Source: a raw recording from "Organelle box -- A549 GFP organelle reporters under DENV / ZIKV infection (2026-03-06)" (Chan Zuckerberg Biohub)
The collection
Live A549 human lung adenocarcinoma cells, each well carrying one GFP-tagged organelle marker, were imaged in 3D every 6 h on a spinning-disk confocal, in two uninfected wells, one Dengue-infected well and one Zika-infected well. It was made to follow organelles and cell shape over time with and without infection. Nobody chose this field for what it shows.

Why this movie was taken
It is one field of uninfected control well A1, a baseline for the infected wells. Left panel: GFP-tagged MAP4, a marker for microtubules, as a maximum projection that may not span the cells' whole depth, reduced in size and shown with gamma 0.7; the brightest parts can saturate. Right panel: label-free phase of the same field, one plane, reconstructed from brightfield. There is no nuclear or infection channel. Scale 0.353 µm per pixel. Only 4 frames, at 0, 6, 12 and 18 h after the first frame, so cells can move, divide or detach unseen between frames. Contrast is fixed across the set; bleaching, drift and focus are not corrected. Fields of one well may overlap and are not independent replicates.

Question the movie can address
Without virus, how do cell number, position and shape, and the distribution of the MAP4 signal, compare across the four time points, if they change at all?

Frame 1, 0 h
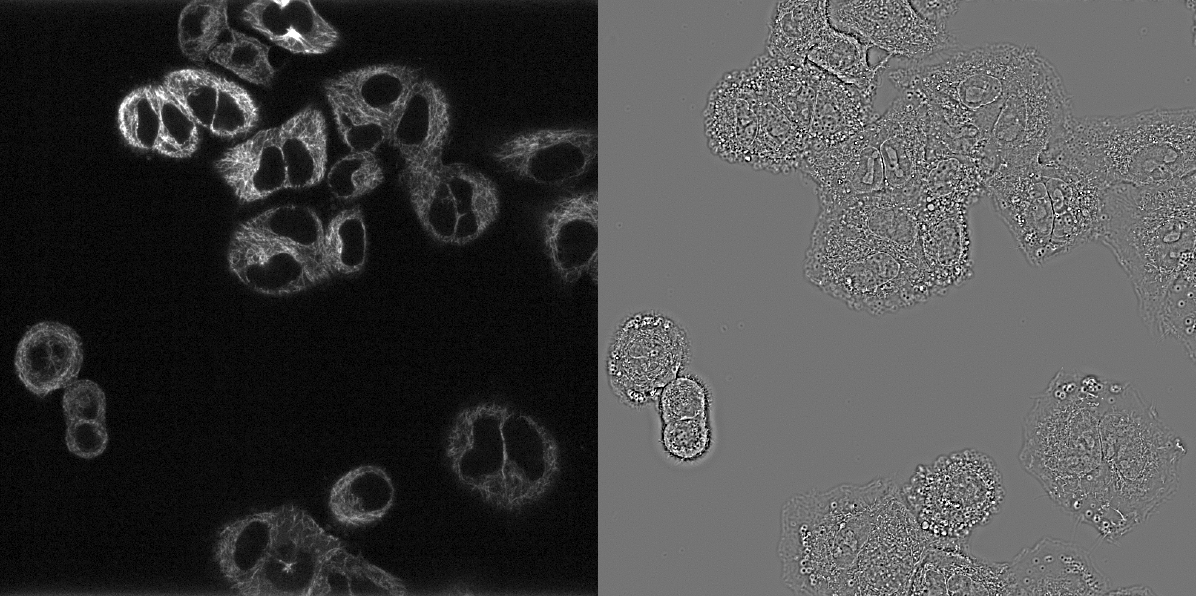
These A549 cells, an epithelial line from human lung adenocarcinoma, are growing as loose islands with open substrate around them. GFP-MAP4 binds along the microtubule lattice; in other work, MAP4 stabilises these polymers and its binding is reduced by phosphorylation, including at a site modified in mitosis [PMC7479186]. Microtubules grow and shrink continuously, supporting cell shape and carrying organelles, then rebuild into a spindle at division. Zika, for example, draws this network into a cage around its replication site [PMC8699624], so this uninfected well asks how much it and the cells change on their own over 18 h.

Most cells are in interphase: fine MAP4 filaments fill the cytoplasm and skirt dark nuclei, which exclude the marker. Phase shows thin spread margins extending past the detectable MAP4 signal, perhaps because the projection misses the lowest layers. Several nuclei lie in close pairs with a thin MAP4-positive strand between them. In the clearest pairs the strand coincides with a sharp seam in phase, which points to two adjoining cells, probably sisters, with microtubules along their shared border. One such pair, at the right of the upper island, already has lobed or divided nuclei on both sides of the seam. A star-shaped focus in the lower island is probably microtubules converging on a centrosome, although a mitotic aster is possible. The small rounded pair at the left may be recent daughters or poorly spread cells. MAP4 brightness differs between neighbours, probably largely through unequal expression.

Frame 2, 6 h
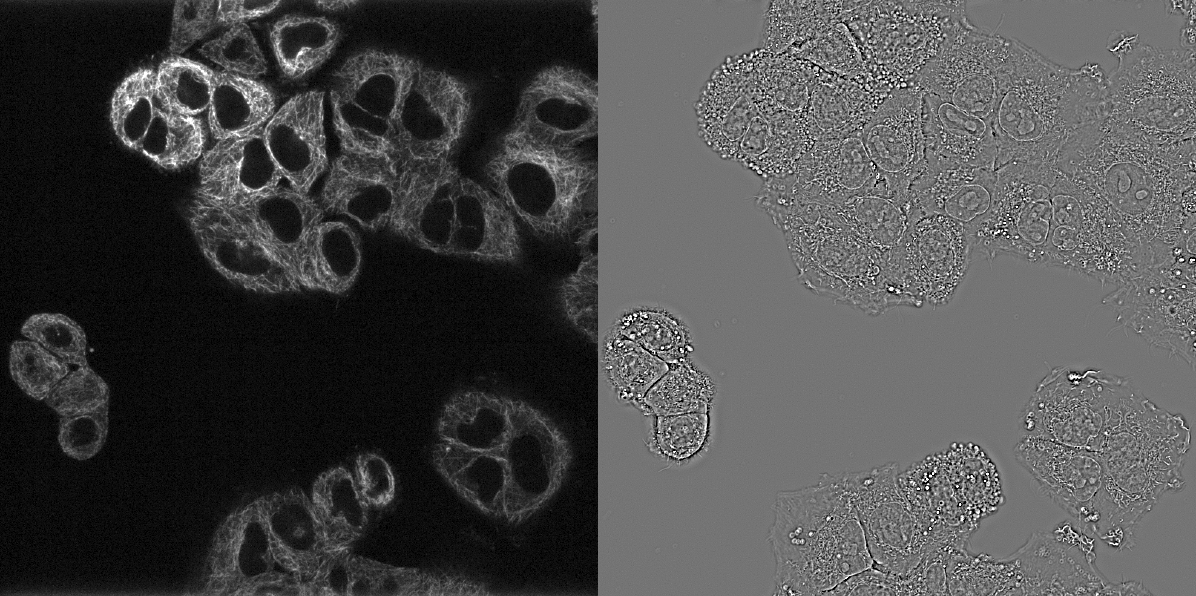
The cells are growing, rearranging and probably dividing without any virus. In the upper island, two pairs of nuclei that shared a thin MAP4 strand at 0 h have drawn apart, each nucleus now sitting in its own microtubule-rich cytoplasm, as expected of sister cells pulling away from a shared border; other pairs remain tightly apposed. The left cluster now has four distinct cells where a large round body and a small pair stood; that body already showed two dark lobes split by a strand, so it may have been two cells, or one just divided. The lower-right island has three nuclear voids instead of two, one of its two cells apparently having divided. The single round cell above the lower island is now two smaller MAP4 profiles, both within the same granular cytoplasm in phase, which favours division. The mitoses themselves fell between frames.

MAP4 filaments now fill much of the space between neighbours, rising from about 60% to 75% of the area that phase shows as cell. Other fields, including wells apart from this one, make the same step at this time, so it is probably shared: cells flattening, or a projection that now samples lower layers, rather than a change particular to these islands. Where the star-shaped focus stood, a cell with a large round interphase nucleus now carries only a faint MAP4 patch over it, so a centrosome that moved or a completed mitosis both remain possible.

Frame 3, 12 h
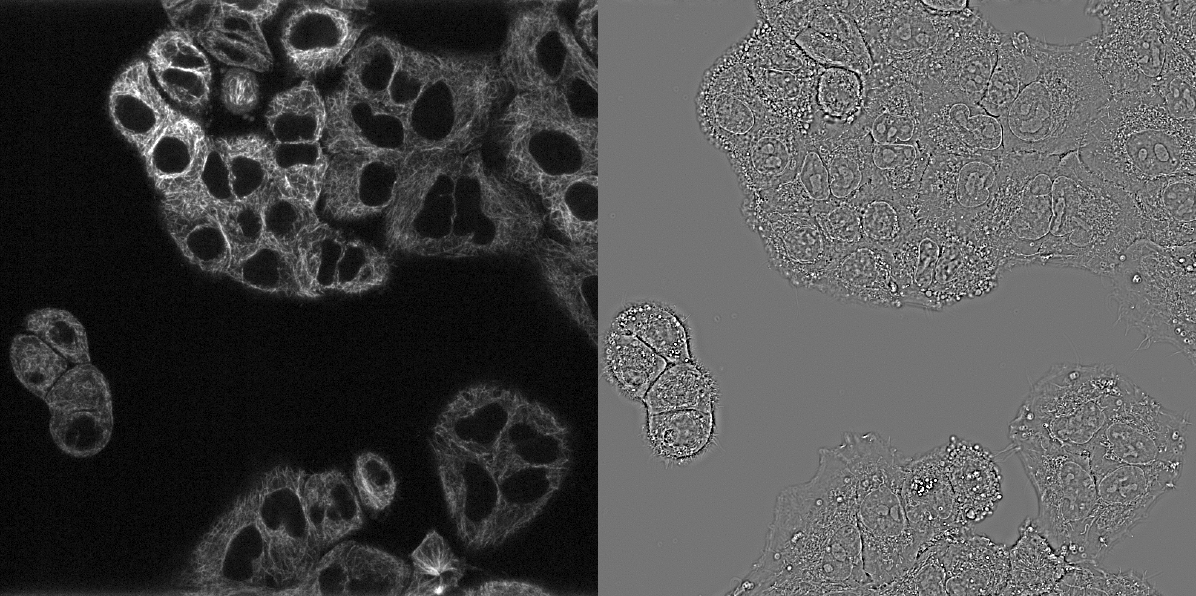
The uninfected cells are dividing in a burst, and one mitosis is now caught directly: a rounded cell in the upper island, about 15 µm across, holds a barrel of aligned MAP4-positive bundles, almost certainly a spindle, in place of the interphase mesh and nuclear void. Some GFP-MAP4 evidently stays on spindle microtubules despite the mitotic phosphorylation known to weaken its binding. Without a DNA marker I can't separate metaphase from early anaphase.

The lower-left part of that island now packs in ten nuclei where five stood at 6 h, the number expected if every cell there divided once within the interval. They were also five at 0 h, so the divisions were bunched rather than steady, perhaps because these neighbours are close relatives still in similar cell-cycle phase. Several sit in pairs with flattened facing sides, a thin MAP4 layer and a contact seam between them, as expected of sister cells that have re-formed interphase arrays, though crowding may contribute. The lower-right island goes from three nuclear voids to four, with two now where its undivided cell lay, so its second founder has probably divided too.

Proliferation is uneven: the left cluster keeps its four compact cells. At the bottom, a small cell shows microtubules fanning from a bright focus, possibly a centrosome or a contracted edge.

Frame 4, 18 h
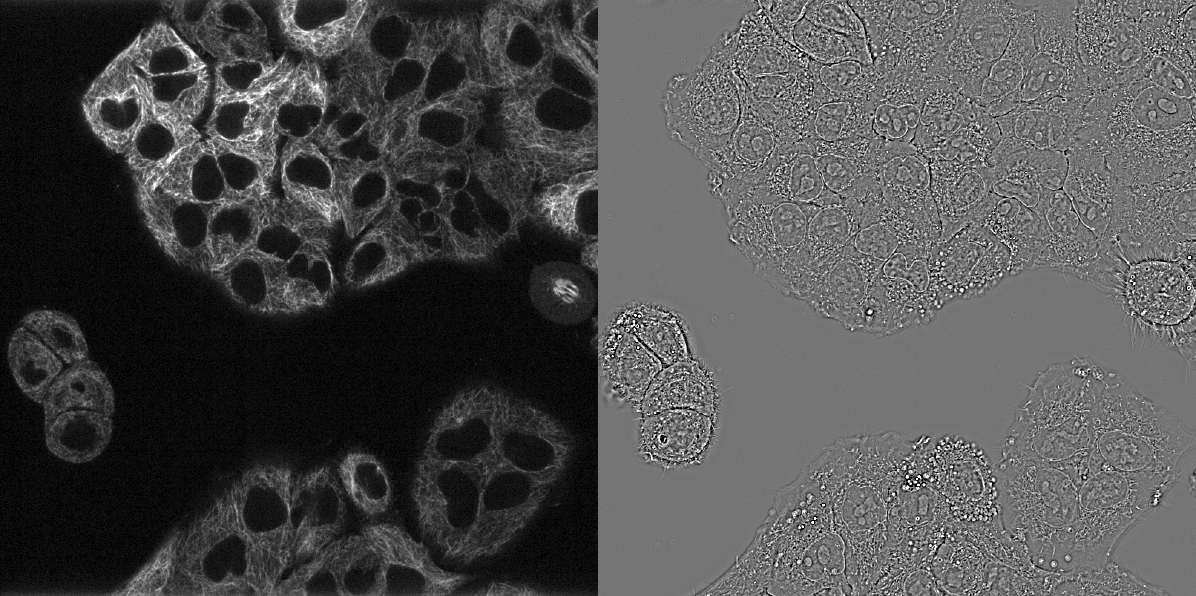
The uninfected population keeps dividing and spreading: along much of its left and lower margins the upper island has advanced roughly 10 µm into open substrate since 12 h, through growth, flattening and probably migration. The 12 h spindle is gone and two adjacent, brightly labelled interphase cells occupy its place, probably its daughters with rebuilt microtubule meshes.

Another cell has rounded at the island's right edge. Its MAP4 is concentrated on a compact spindle within dim, diffuse cytoplasm, as expected if much of the marker has left the microtubules, and phase shows spikes around it, probably retraction fibres that keep a rounded mitotic cell anchored. Several interphase nuclei are indented beside dense MAP4; in one, microtubules converge on a bright focus, probably the centrosome. Farther right, the adjoining pair with lobed nuclei has given way to a cluster of small, irregular voids. Phase outlines most of these as nuclei with envelopes and nucleoli, divided by contact seams into about four cells, so both members of the pair probably divided and passed on abnormal nuclear shape, although the mitoses were not seen.

The left cluster stays at four cells, its MAP4 footprint only about 9% larger than at 12 h, and the lower-right island stays at four nuclei. Baseline microtubule remodelling therefore includes cell-cycle turnover and spreading, at uneven rates.

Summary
These uninfected A549 cells cycle and spread as cohesive islands, and their microtubules switch between two states. In interphase, MAP4-decorated filaments form a mesh around each nucleus, where they support cell shape and organelle transport. At mitosis the mesh is replaced by a spindle, and daughters then rebuild the mesh.

At 0 h the cells formed loose islands with several closely paired nuclei, the clearest of them separated by a cell border visible in phase. By 6 h some pairs had drawn apart into distinct MAP4-filled cells, the left cluster had four cells, and the lower-right island had gone from two nuclei to three. At 12 h a rounded cell in the upper island held a barrel-shaped spindle, the lower-left part of that island had doubled from five nuclei to ten, and the lower-right island had four nuclei. By 18 h two interphase cells stood where that spindle had been, another cell had rounded around a spindle at the island's right edge, and the upper island had advanced about 10 µm into open substrate. Most divisions fell between frames, so I infer them from cell number and pairing.

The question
The movie answers this partly. Cell number rises without virus, most clearly in the lower-right island (two, three, four and four nuclei at 0, 6, 12 and 18 h) and in the lower-left part of the upper island (five, five, ten and ten). Cells cover about 47, 56, 61 and 66% of the field in phase, while island positions stay similar. Interphase MAP4 remains filamentous and perinuclear throughout, with steady brightness, and concentrates on spindles at 12 and 18 h. It fills more of each cell's area from 6 h, but fields in other wells change the same way at the same time, so shared flattening or imaging depth may explain much of that. I see no progressive collapse of the network. Six-hour gaps, cells crossing the field edge, limited depth and the lack of a nuclear marker prevent exact counts or lineages, and one field cannot define the well's variability.

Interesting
1. The left cluster holds four compact cells from 6 to 18 h. They do enlarge, their MAP4 footprint growing about 16%, but add no cell and stay far less spread than the four-cell lower-right island. Weak adhesion, slow cycling or stress could explain this. The persistence is clear, the cause unknown. Cell-cycle reporters, focal-adhesion staining and faster imaging would test it.

2. Two adjoining cells in the upper island have lobed or divided nuclei from 0 to 12 h; at 18 h about four cells lie there, again with lobed or multiple nuclei outlined in phase. The pair probably divided and its daughters inherited or repeated the nuclear defect, as can happen in chromosomally unstable tumour cells. I am moderately confident that the voids are nuclei, less in the lineage. DNA and membrane labels, imaged every few minutes, would decide.

3. Bright MAP4 cells stay grouped at the upper island's left side throughout, about 1.6 to 2 times brighter than their neighbours, and grow from four cells to six, probably including the daughters of the 12 h spindle. Daughters may inherit expression level, giving clonal patches; shared cell thickness or depth could contribute. I am fairly confident in the grouping, less in inheritance. Lineage tracking with full-depth intensity, and a second marker for total tubulin, would separate these and show whether high MAP4 alters microtubule stability.

